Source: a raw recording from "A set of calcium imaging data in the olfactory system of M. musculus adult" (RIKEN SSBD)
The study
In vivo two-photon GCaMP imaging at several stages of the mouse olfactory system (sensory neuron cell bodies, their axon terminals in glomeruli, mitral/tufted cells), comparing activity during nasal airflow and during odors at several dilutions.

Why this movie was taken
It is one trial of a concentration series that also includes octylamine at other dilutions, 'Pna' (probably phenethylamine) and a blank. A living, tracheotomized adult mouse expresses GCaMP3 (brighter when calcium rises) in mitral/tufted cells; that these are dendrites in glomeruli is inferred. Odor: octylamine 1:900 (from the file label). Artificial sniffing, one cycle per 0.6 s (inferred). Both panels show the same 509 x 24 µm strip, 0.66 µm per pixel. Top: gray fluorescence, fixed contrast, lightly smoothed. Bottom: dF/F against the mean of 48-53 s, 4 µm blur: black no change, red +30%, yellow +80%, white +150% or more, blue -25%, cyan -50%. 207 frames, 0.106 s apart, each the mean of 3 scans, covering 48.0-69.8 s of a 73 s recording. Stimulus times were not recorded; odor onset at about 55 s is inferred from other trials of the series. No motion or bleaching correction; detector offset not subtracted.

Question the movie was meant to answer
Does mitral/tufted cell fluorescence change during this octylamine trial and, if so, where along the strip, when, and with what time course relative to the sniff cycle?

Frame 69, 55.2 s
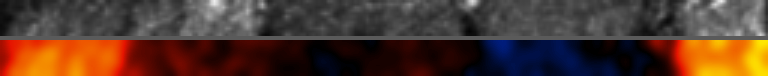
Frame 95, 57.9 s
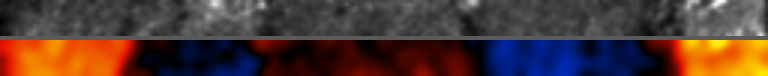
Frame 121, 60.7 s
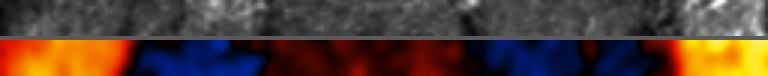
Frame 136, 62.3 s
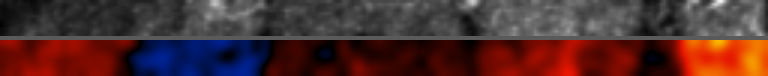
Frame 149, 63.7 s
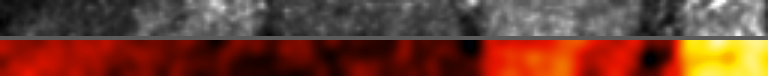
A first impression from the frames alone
One glomerulus reverses from odor suppression to strong, lasting excitation around the probable odor end. Seen: these tufts sink 7-14% below baseline from about 55 s. They start to lift near 59.5 s, cross baseline near 61.2 s, climb to about 70% by 67-68 s and are still high at 69.8 s. Known: release from suppression alone should only restore baseline, and rebound bursts are usually brief. Slowly building glutamate input exists in some glomeruli (PMC8059884). Inference: recovery seems to begin before the probable odor end and then builds over many sniffs. This favours slow excitation that emerges from, or is masked by, inhibition, or a concentration window in which falling octylamine activates a receptor that higher octylamine suppresses. The late rise was only about 10% in the 1:8100 trial, so it may need strong preceding odor.

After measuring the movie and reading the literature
Silenced glomerulus returns bright and late in sniff
In one of two octylamine trials examined, the output-cell dendrites of one (or two adjoining) smell-processing units in a mouse's brain first fell silent, then about five seconds later grew bright and stayed bright to the end of the clip, pulsing roughly a third of a sniff later than before the odor.

Three tests the mechanism needs are missing: a repeat of 1:900, recorded valve times, and a measure of receptor input or inhibition. What follows is a confirmed event in 1 of 5 movies from one mouse, with an untested cause.

At 55 s octylamine 1:900 excites the outer glomeruli. The territory at x 160-212 instead loses about 12% of its fluorescence and almost all sniff-locked modulation. It then reverses: it crosses baseline at 61.3 s, reaches 70% at 67 s and is 64% up when the clip ends. It contains two adjoining patches that act alike, so 'one glomerulus' may be two. Blank, octylamine 1:8100 and both Pna trials show no comparable rise (0 of 4; largest late block 0.12). Drift, repeated frames and saturation do not account for it.

Timing is less secure than the first reader, or my first draft, held. The rise begins at about 59.6-60.4 s. Markers of odor end range from 59.6 to 62 s depending on the trend fitted, so whether it starts before odor ends is unresolved. It does start 1.2-1.9 s before the same tissue recovers in the 1:8100 trial.

The new measurement is phase within the sniff. Relative to a stable region in the same frames, the patch moves from +47 degrees at rest to +151 to +159 afterwards, about 0.18 s later. All 13 blocks in the patch shift by 93-111 degrees; none of 51 corresponding blocks in the other four movies exceeds 26. The gray panel agrees. The same tufts brightened by Pna 1:300 keep their resting phase, so brightness alone does not do this. Smaller phase changes do occur elsewhere, in A, B and E. A simple return of the resting rhythm is therefore unlikely. A new late input is one reading; inhibition delaying an existing input is another.

Octylamine effects linger: the right-hand glomerulus stays at 0.7-0.9 after octylamine but is silent by about 63 s after Pna. Against lingering as the whole answer, this is equal after 1:8100, where the patch barely rises. I favour slow excitation first masked by inhibition (about 45%). An off-response (20%), a concentration window (15%) and a late-arriving chemical (12%) remain.

Nearest opened work reports occasional mitral off-responses and slowly building responses (PMC4219419) and OFF glomerular regions (PMC3578271). A whole-tuft reversal with a phase delay was not in the passages read. The likely source, Iwata et al. 2017, could not be opened and may plot this trial. Repeats at 1:900 with varied, recorded odor duration would decide between onset- and offset-driven accounts.

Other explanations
1. Circuit off-response or rebound, with inhibition reshaping phase (about 20%; raised because the lead over odor end failed). FOR: mitral off-responses are published; the start lies near possible odor end. AGAINST: slow 7 s build; suppression of similar depth at 1:8100 and in late Pna gives no comparable rise.
2. Falling octylamine crosses a concentration window (about 15%). FOR: E also moves later after odor (-47 to 0 deg). AGAINST: 1:8100 and its washout never raise G beyond about 0.12.
3. A different chemical arriving late: metabolite, impurity, carry-over (about 12%). FOR: new phase, slow build; baseline phase of E in the 1:900 trial (+10 deg) differs from blank and Pna (-102 to -112) and resembles its own post-octylamine phase (0), hinting at residue from earlier trials, though amplitude is low. AGAINST: nothing identifies a chemical.
4. Unrecorded second stimulus or flow change (about 5%). FOR: blank shows small changes near 62 s (B +0.12, C +0.05, E +0.09). AGAINST: blank G then falls.
5. Spontaneous state change (about 2%). Blank G wanders by +0.15/-0.11 but its phase shifts by at most 5 deg per block.
6. Motion, focus or scatter (about 1%). Drift <=0.15 px; texture correlation in the static region 0.94-0.99; sniff-locked movement 0.001-0.022 px. It does double late in the trial (0.011 to 0.022 px), as it rises at 1:8100 (0.014 to 0.019 px) with no phase delay there.

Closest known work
Nearest opened: PMC4219419 (passages). Same: mitral cells occasionally give off-responses, and some responses build during long stimuli. Differs: cell bodies, no off-responses in almost 1000 external tufted cell-odor pairs, no within-trial reversal with a phase delay in the passages read. What is left as new is that combination in a whole glomerular tuft.
PMC3578271 (passages): OFF responses in 3% of juxtaglomerular cells and 2% of glomerular regions (of 91 responding), tested for offset with three durations. Differs: transient.
PMC8059884 (passages): slow facilitating and prolonged glutamate signals on mitral/tufted dendrites. Differs: no suppression-to-excitation reversal in the passages read.
PMC11908152 (passages): suppression and excitation exchange with concentration. Differs: across concentrations, not within a trial.
PMC7378796 (passages): sniff-locking; mitral cells described as using phase advance. Differs in direction.
PMC9352350, PMC7335155, PMC5890244 (passages): no match in the passages read. Patterson et al. 2013 (odor afterimages) is a lead from memory, not found by search 21.

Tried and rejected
REJECTED OF MY OWN: (a) that the rise precedes odor end by 1-2 s: criterion-dependent (a check against); (b) the wording 'opposite to its normal beat': the shift from its own rest is 105-110 deg, only the relation to neighbours is near opposite; (c) that phase proves a new input: inhibition could shift it.
DATA PROCESSING: movie frames average 3 scans, giving about 5.6 samples per sniff; adequate for the 1.67 Hz fundamental but not for finer latency, and the shift is measured against C in the same frames. The 4 um blur and dF/F scaling are not the cause, since the gray panel gives the same phase. The clip begins at 48 s and ends at 69.8 of 73 s, so the decay is unseen. Choice of baseline cannot create the rise, visible in gray. Whether gray contrast is comparable between trials is assumed; G is about twice as bright in the blank before odor, other regions 1.3-1.8x.
BRIGHTNESS as cause of the phase change: the same tufts at +0.38 under Pna 1:300 keep +53 deg.
OTHER PHASE CHANGES, against uniqueness: two A blocks in Pna 1:100 shift by -92 and -81 deg; E and B phases change during or after odor. In the suppressed period G's phase is noise (amplitude 0.002). G2 is noisy at 60-60.6 s.
NOT DONE: two searches were refused, so metabolism and further Imai-group papers were not searched.

